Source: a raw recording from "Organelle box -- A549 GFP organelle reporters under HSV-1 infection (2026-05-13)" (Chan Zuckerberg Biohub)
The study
Live A549 human lung adenocarcinoma cells, each well carrying one GFP-tagged organelle marker, are filmed uninfected or after adding mCherry-tagged herpes simplex virus 1 (HSV-1).

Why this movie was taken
It is one of 16 fields of infected well B3 (MOI 3) with the LAMP1 marker; 9 fields of uninfected well A3 are the control. The collection records organelles and cell state over time with and without virus; this field was not chosen for what it shows. Four panels show one field: top left, GFP-LAMP1 (lysosome marker), a maximum projection that may not span the cells' whole depth; top right, label-free phase reconstructed from brightfield, one plane; bottom left, viral mCherry, which fills infected cells, one plane; bottom right, Hoechst (DNA), one plane. Spinning-disk confocal, 0.352 µm per pixel. There are only 8 frames, at 0, 3, 6, 9, 12, 15, 18 and 21 h after virus addition, so cells can move, divide or detach unseen between frames. Fluorescence has fixed contrast and gamma 0.7; the brightest parts can saturate. Bleaching, drift and focus are uncorrected. Fields of one well may overlap and are not independent replicates.

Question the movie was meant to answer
Do LAMP1 distribution, cell shape, nuclei and viral mCherry signal change over 21 h after virus addition, and if so when and in which cells?

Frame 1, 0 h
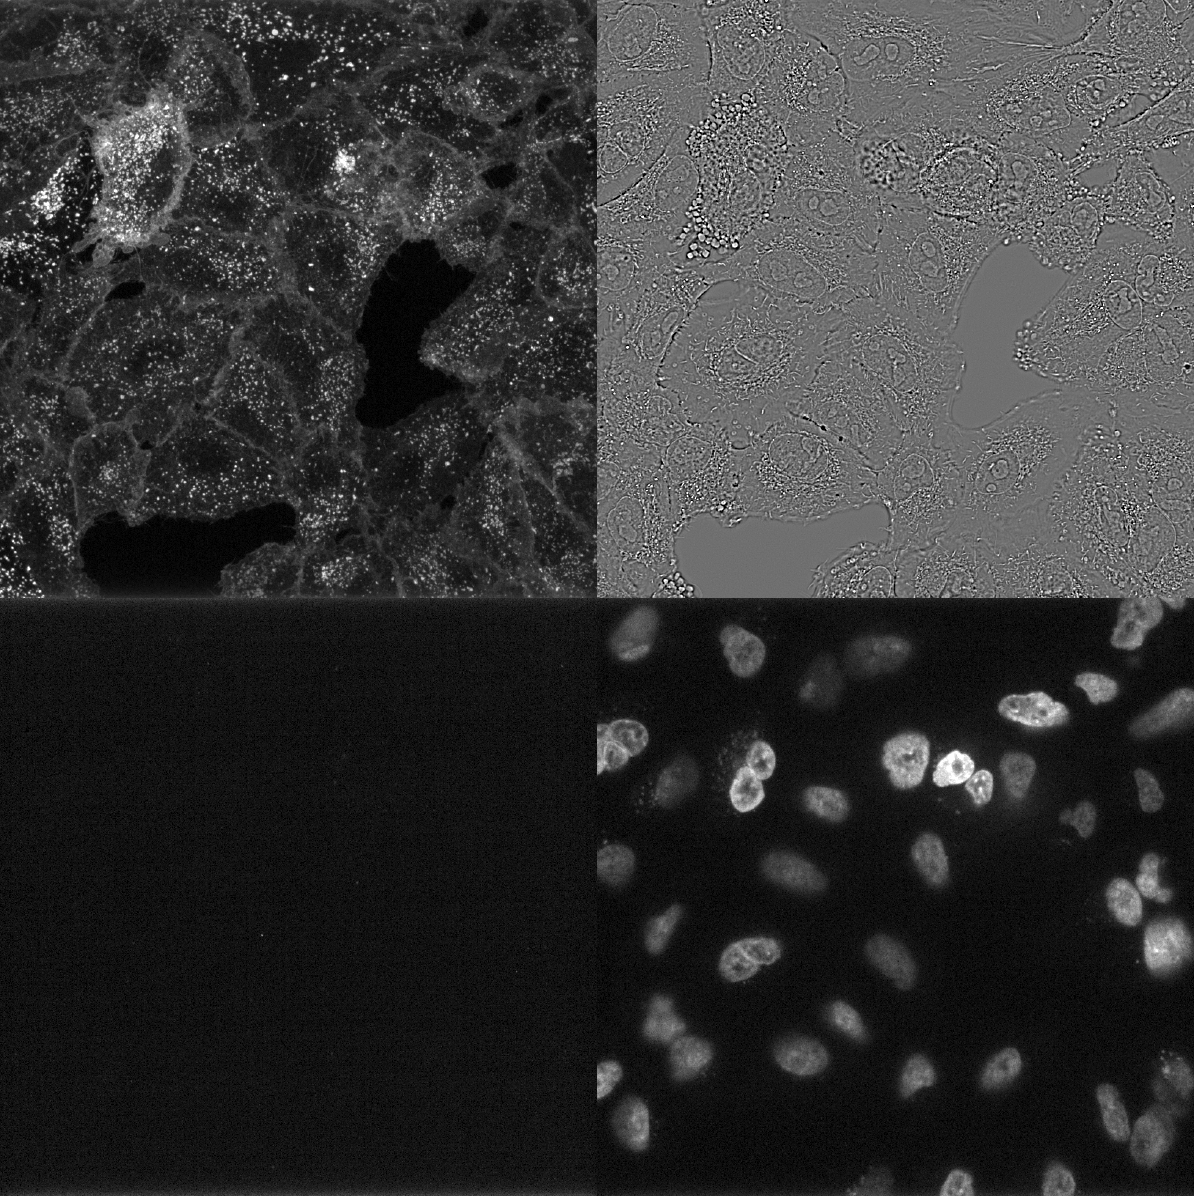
These are A549 lung epithelial cells spread in a nearly confluent sheet, each keeping a population of lysosomes that receive endocytic and autophagic cargo and digest it. GFP-LAMP1 sits in the lysosome and late-endosome membrane and marks them as hundreds of separate puncta spread through the cytoplasm, clustered beside the nucleus in some cells. It also faintly outlines cell borders, probably because some LAMP1 travels through the plasma membrane, as is known when it is overexpressed.

HSV-1 is known to deliver its genome to the nucleus, replicate there, and acquire its final envelope from cytoplasmic trans-Golgi and endosomal membranes. The experiment asks whether this takeover rearranges lysosomes, nuclei and cell shape. At MOI 3, about 95% of cells should receive infectious virus if the titre holds.

No cell yet shows mCherry, as expected before viral genes are expressed. Most cells are flat, with oval or lobed nuclei and clear nucleoli. The sheet is not uniform, though: one LAMP1-rich cell with paired nuclei has a border of blebs or vesicles, and a few granular, raised cells near the upper centre overlie compact, Hoechst-bright nuclei. These cells were probably stressed or dying before infection could act, so similar changes later cannot automatically be blamed on virus.

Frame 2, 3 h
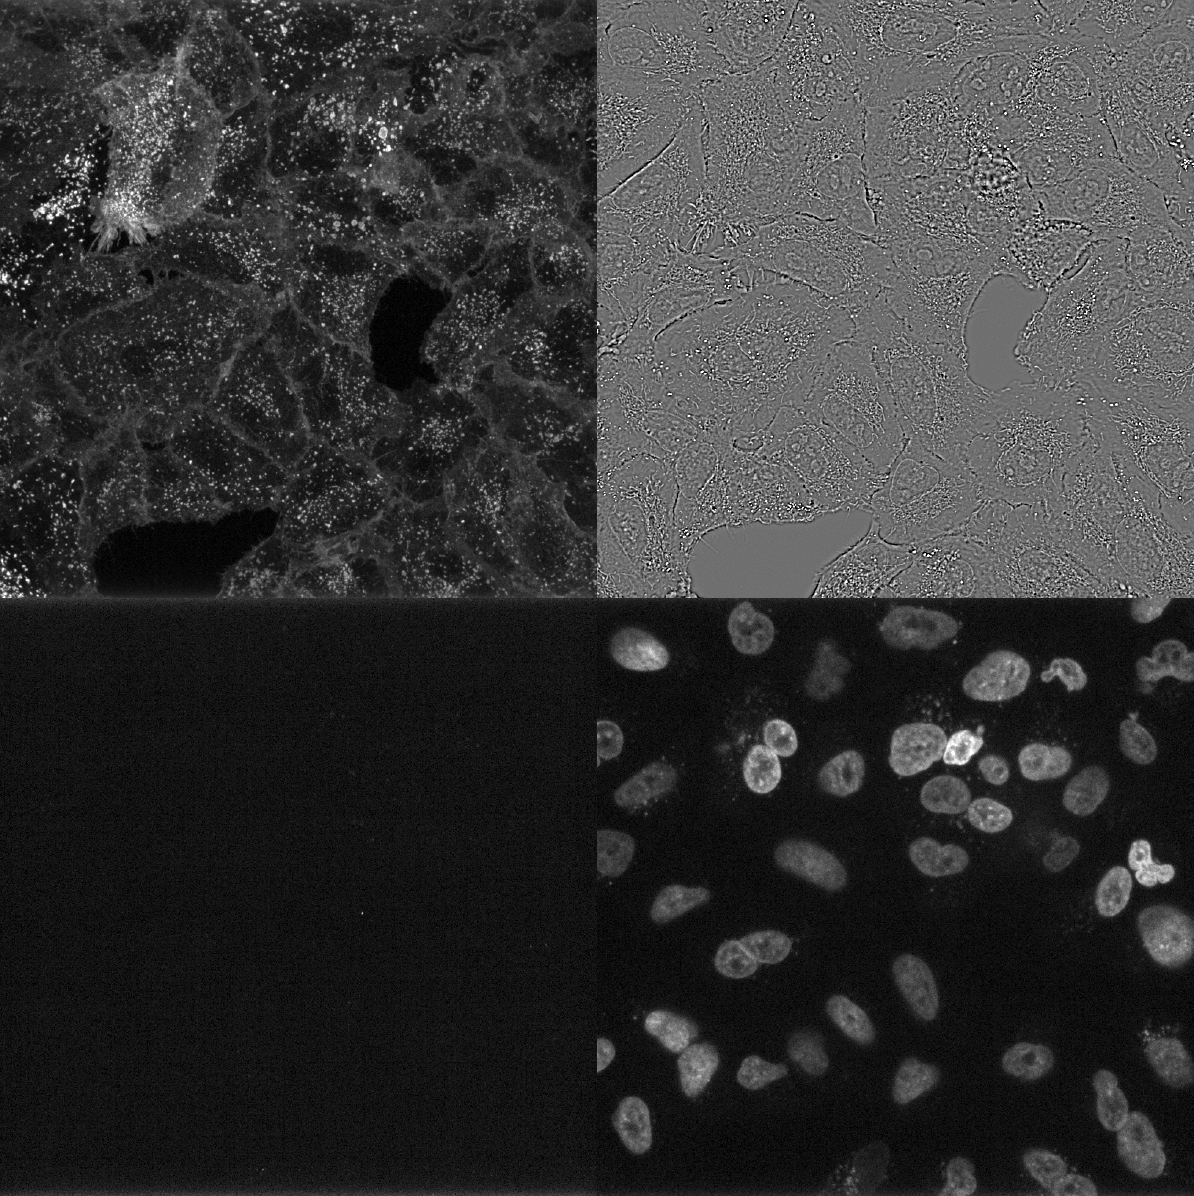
The sheet is still spreading and closing its gaps, with no visible sign of viral takeover. Cells around the central gap have advanced over bare substrate, shrinking it markedly, while the lower gap narrows less. Many nuclei look broader, as expected if cells flatten, though better focus may contribute.

The LAMP1-rich cell with paired nuclei has lost its bleb border and flattened, leaving a fringe of fine projections, probably retraction fibres or ruffles, at its lower edge. It was therefore not dying, as I suggested; its blebbing was reversible, perhaps from handling stress or incomplete spreading. Near the upper centre, a granular, raised cell and a compact, Hoechst-bright nucleus persist, with enlarged LAMP1 structures nearby, possibly swollen lysosomes in a stressed cell.

Elsewhere lysosomes remain scattered puncta. mCherry is still absent, but HSV-1 could already be in nuclei: early viral expression is known to begin within hours, and the reporter must accumulate and mature before it shows.

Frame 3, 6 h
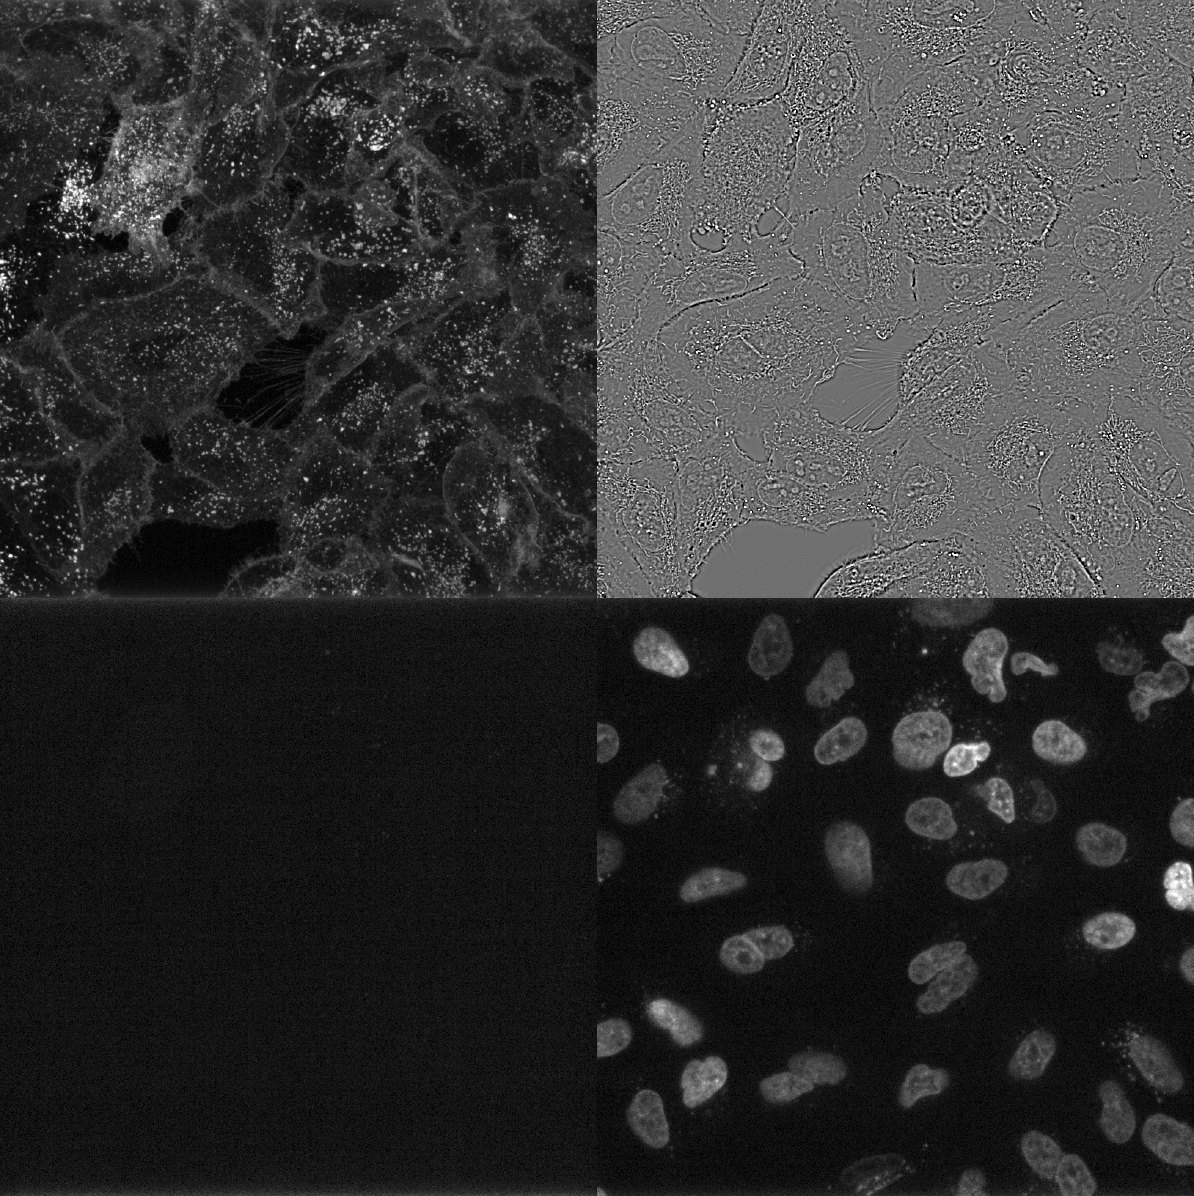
The cells are still migrating, so the sheet is rearranging its gaps more than simply closing them, while the first trace of viral expression appears in one cell. Cells now cover the old central opening, while bare substrate has appeared to its left, beside the large spread cell. The cell on the far side of this new gap trails long, fine LAMP1-marked fibres across it. These are probably retraction fibres, membrane tethers left on the substrate as it moved toward the old gap. Two nuclei now lie close together in that area, but a 3 h interval cannot separate migration from an unseen division.

The LAMP1-rich cell has narrowed and lost most of its projecting fringe, and a small hole has opened beside it, suggesting that it pulled back. The same cell now carries very faint mCherry throughout its outline. GFP bleed-through is unlikely, because it was brighter in LAMP1 earlier without any such signal. Its retraction could therefore be an early effect of virus, although it blebbed at 0 h.

At the bottom edge, a dim nucleus has become hollow, with a Hoechst rim and no mCherry; replication may have begun there before the reporter shows, though a single plane can mimic this. Elsewhere lysosomes remain scattered puncta and nuclei show no common change.

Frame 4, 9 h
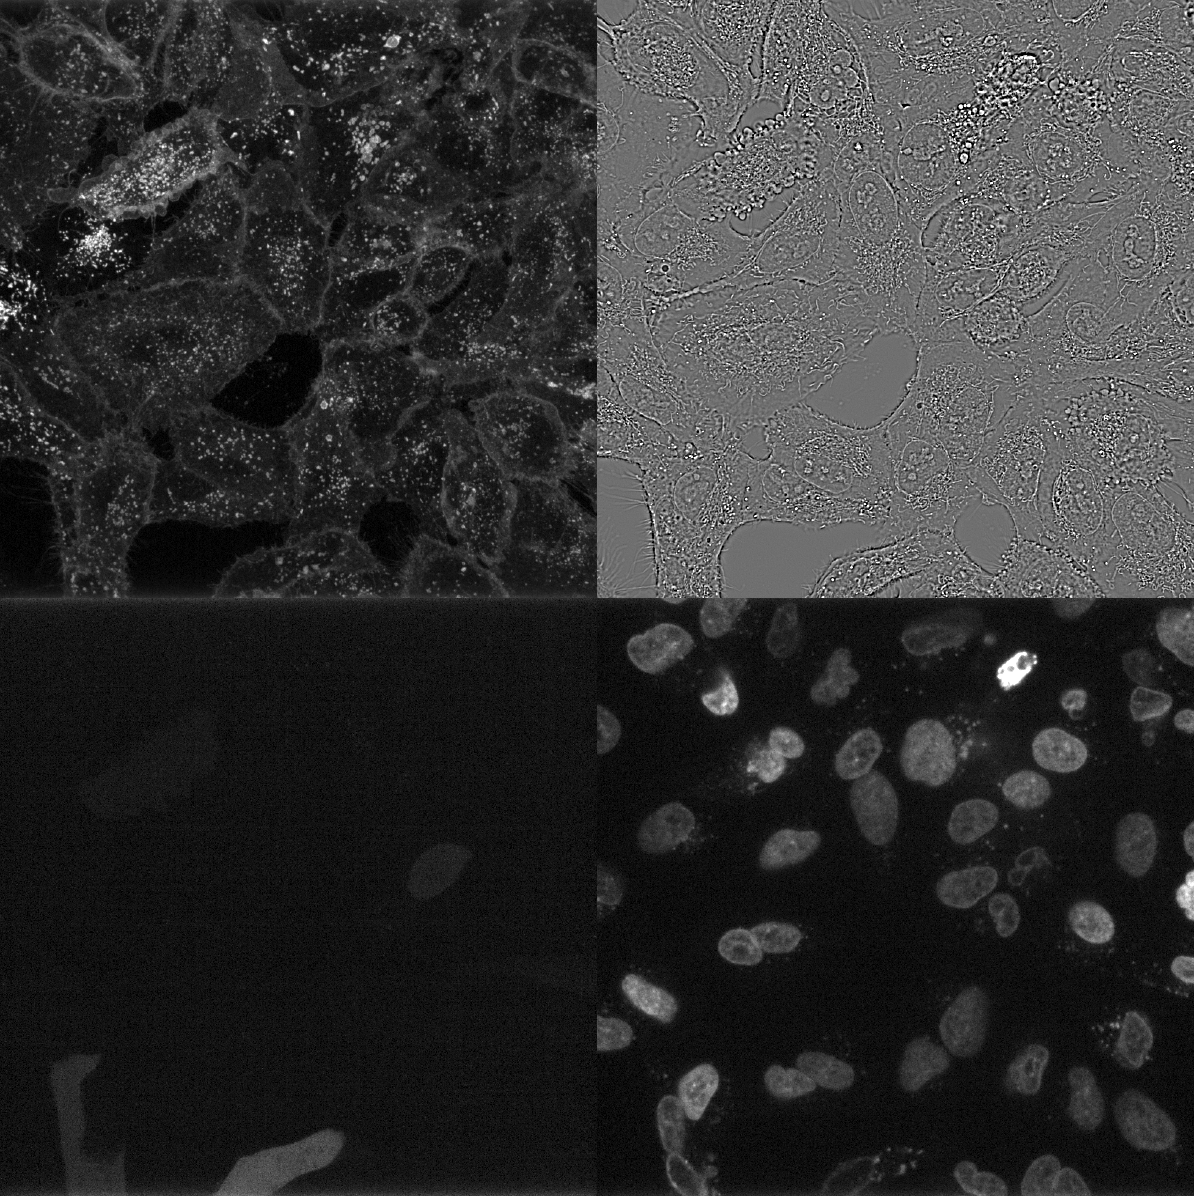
Infection is now plain: five of roughly 45 cells have made enough viral mCherry to detect. It is strongest in two elongated cells bordering the lower gaps, and fainter in a small rounded cell in the right half, in the LAMP1-rich cell, whose trace at 6 h has more than doubled, and barely in a tapering process at the right edge. This staggered onset probably reflects differences in virus dose and host state; even at MOI 5, onset in Vero cells is known to vary by more than 3 h (PMC5671993). mCherry-negative cells may still be infected.

In three of the positive cells, nuclei are dim with rim-like Hoechst. HSV-1 replication compartments are known to push host chromatin to the nuclear edge (PMC6832731), although one plane can mimic this, and the lowest cell's nucleus already looked hollow at 6 h.

The LAMP1-rich cell has contracted and blebs again; having blebbed at 0 h, it cannot be blamed on virus alone. Near the top, a raised, granular cell with intensely condensed chromatin is probably dying, without detectable mCherry. New gaps have opened at the lower left and lower right, suggesting retraction or migration. Lysosomes remain scattered puncta, even in positive cells.

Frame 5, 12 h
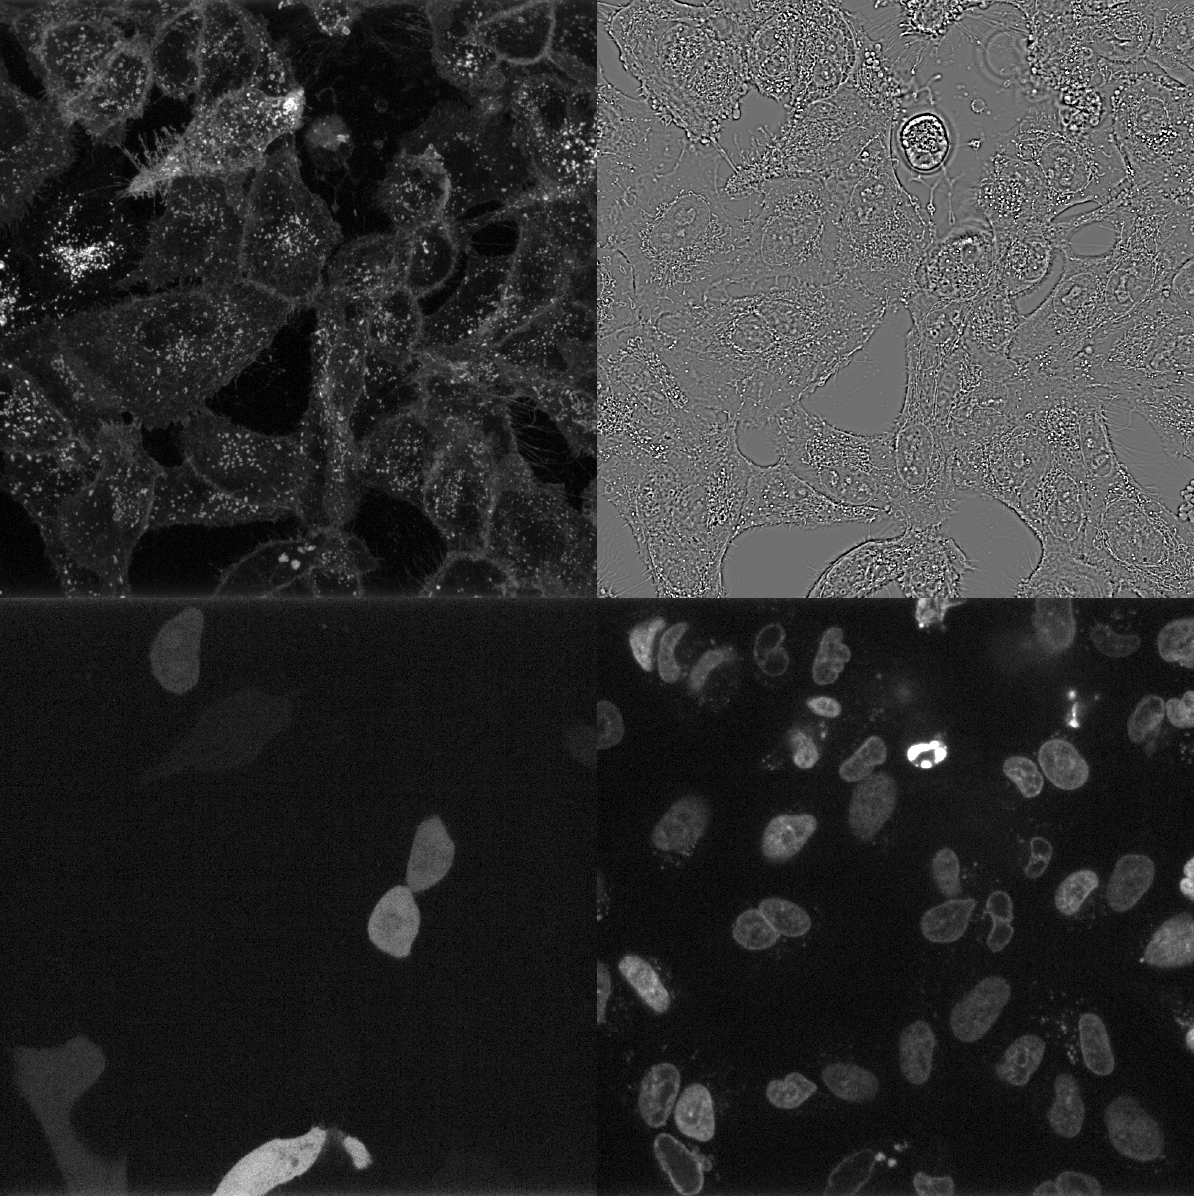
Viral expression is spreading to more cells, and where it strengthens the nuclei are remodelled. About seven cells carry mCherry, and the cell at the bottom edge has brightened most. Two newly positive cells, one near the top left and one beside the earlier small rounded cell, had dim or patchy nuclei at 9 h that are now hollow with Hoechst rims. This supports chromatin being pushed outward by replication compartments. The adjacent pair could be cell-to-cell spread or independent, staggered infections. A third new positive body is cut by the right edge, beside a cell with a patchy, rimmed nucleus.

The brightest cell now has enlarged LAMP1 bodies overlapping Hoechst puncta. Such puncta lay beside its nucleus at 3 h and also occur over lysosomes in uninfected cells, so the dye is probably just retained there; the enlargement is the change. In the pair's upper cell, lysosomes have begun to gather in one spot.

The LAMP1-rich cell has lost its blebs, elongated and moved, trailing fibres, while its mCherry stays faint.

Near the upper centre a large new gap has opened around a rounded cell with intensely condensed chromatin, and a nearby granular cell's nucleus has condensed too. Both lack mCherry, so these deaths do not track the reporter.

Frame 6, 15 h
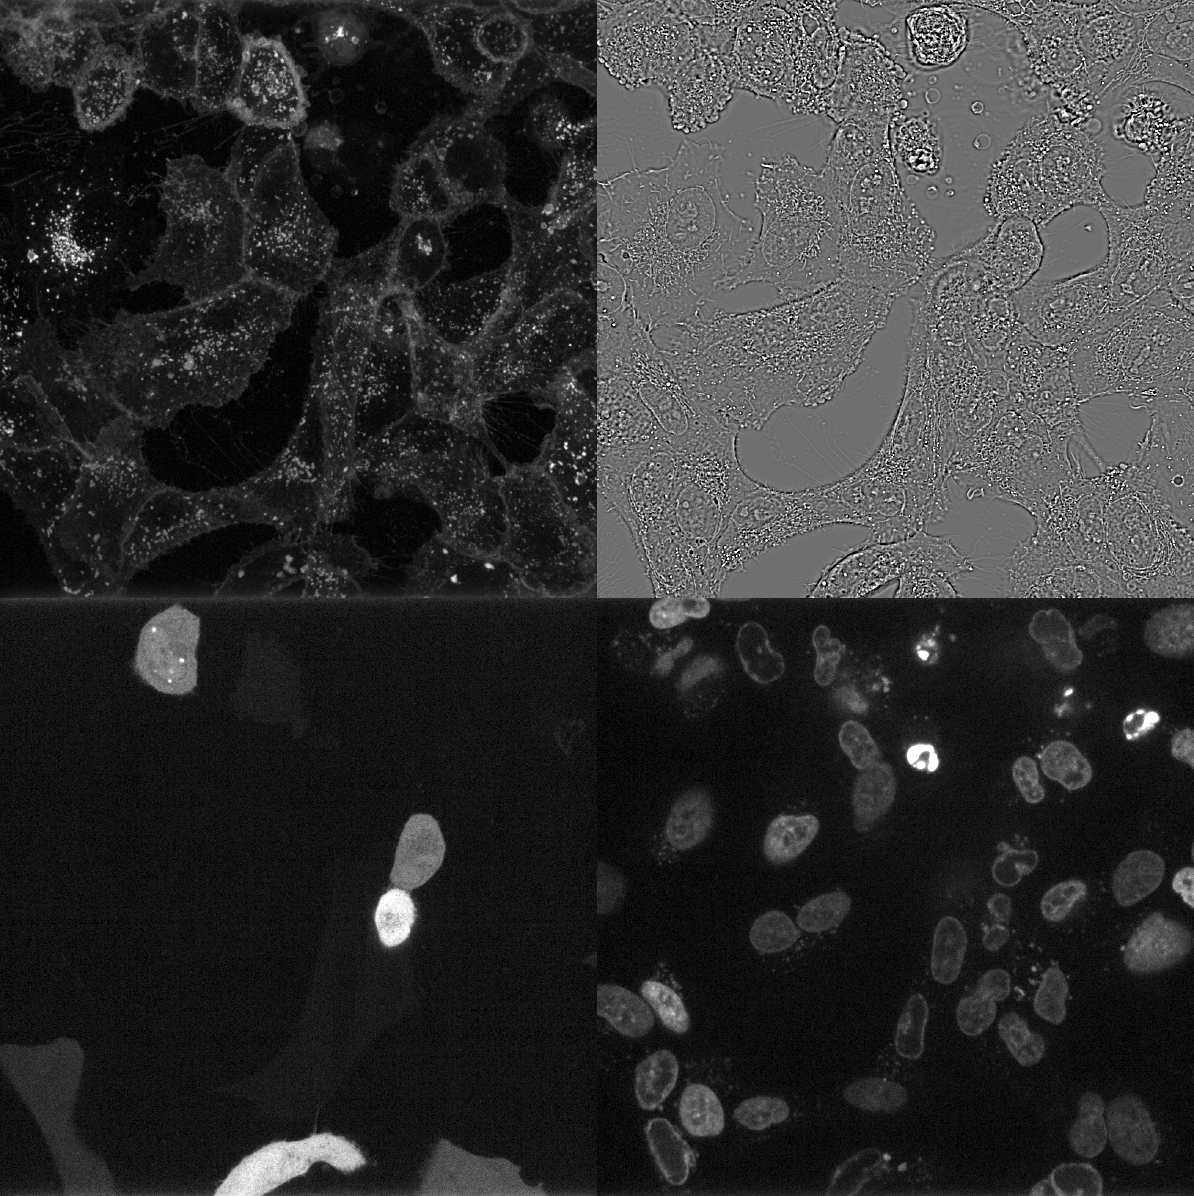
Infection is deepening in cells already positive while it slowly recruits new ones. About eight cells now carry mCherry. A cell at the bottom right has become clearly positive. Below the adjacent pair, faint mCherry fills two long strips on either side of a narrow mCherry-poor band, so at least two cells probably overlap there; contact fits local spread, but late independent infection remains possible.

In the pair, the lower cell has contracted and brightened sharply, since expression and shrinkage both concentrate the reporter. The upper cell's lysosomes have gathered further into one compact cluster near its hollow, lobed nucleus, suggesting microtubule-based inward transport or lost cytoplasmic space. The bottom-right cell has a hollow nucleus and a few enlarged LAMP1 bodies. Enlarged bodies also appear in the large mCherry-negative cell beside the central gap, so they do not require visible virus.

The top-left cell's hollow nucleus has broadened, and bright mCherry puncta now lie at its edge without matching LAMP1, favouring nuclear viral assemblies over lysosomes.

The LAMP1-rich cell has rounded and moved up, still faintly positive. Mostly mCherry-negative cells border the enlarged central gap. Near the right edge, the cell with the rimmed nucleus has rounded with condensed chromatin. The neighbouring mCherry body is reduced to a thin remnant around LAMP1 vesicles, so infection may have contributed to this death.

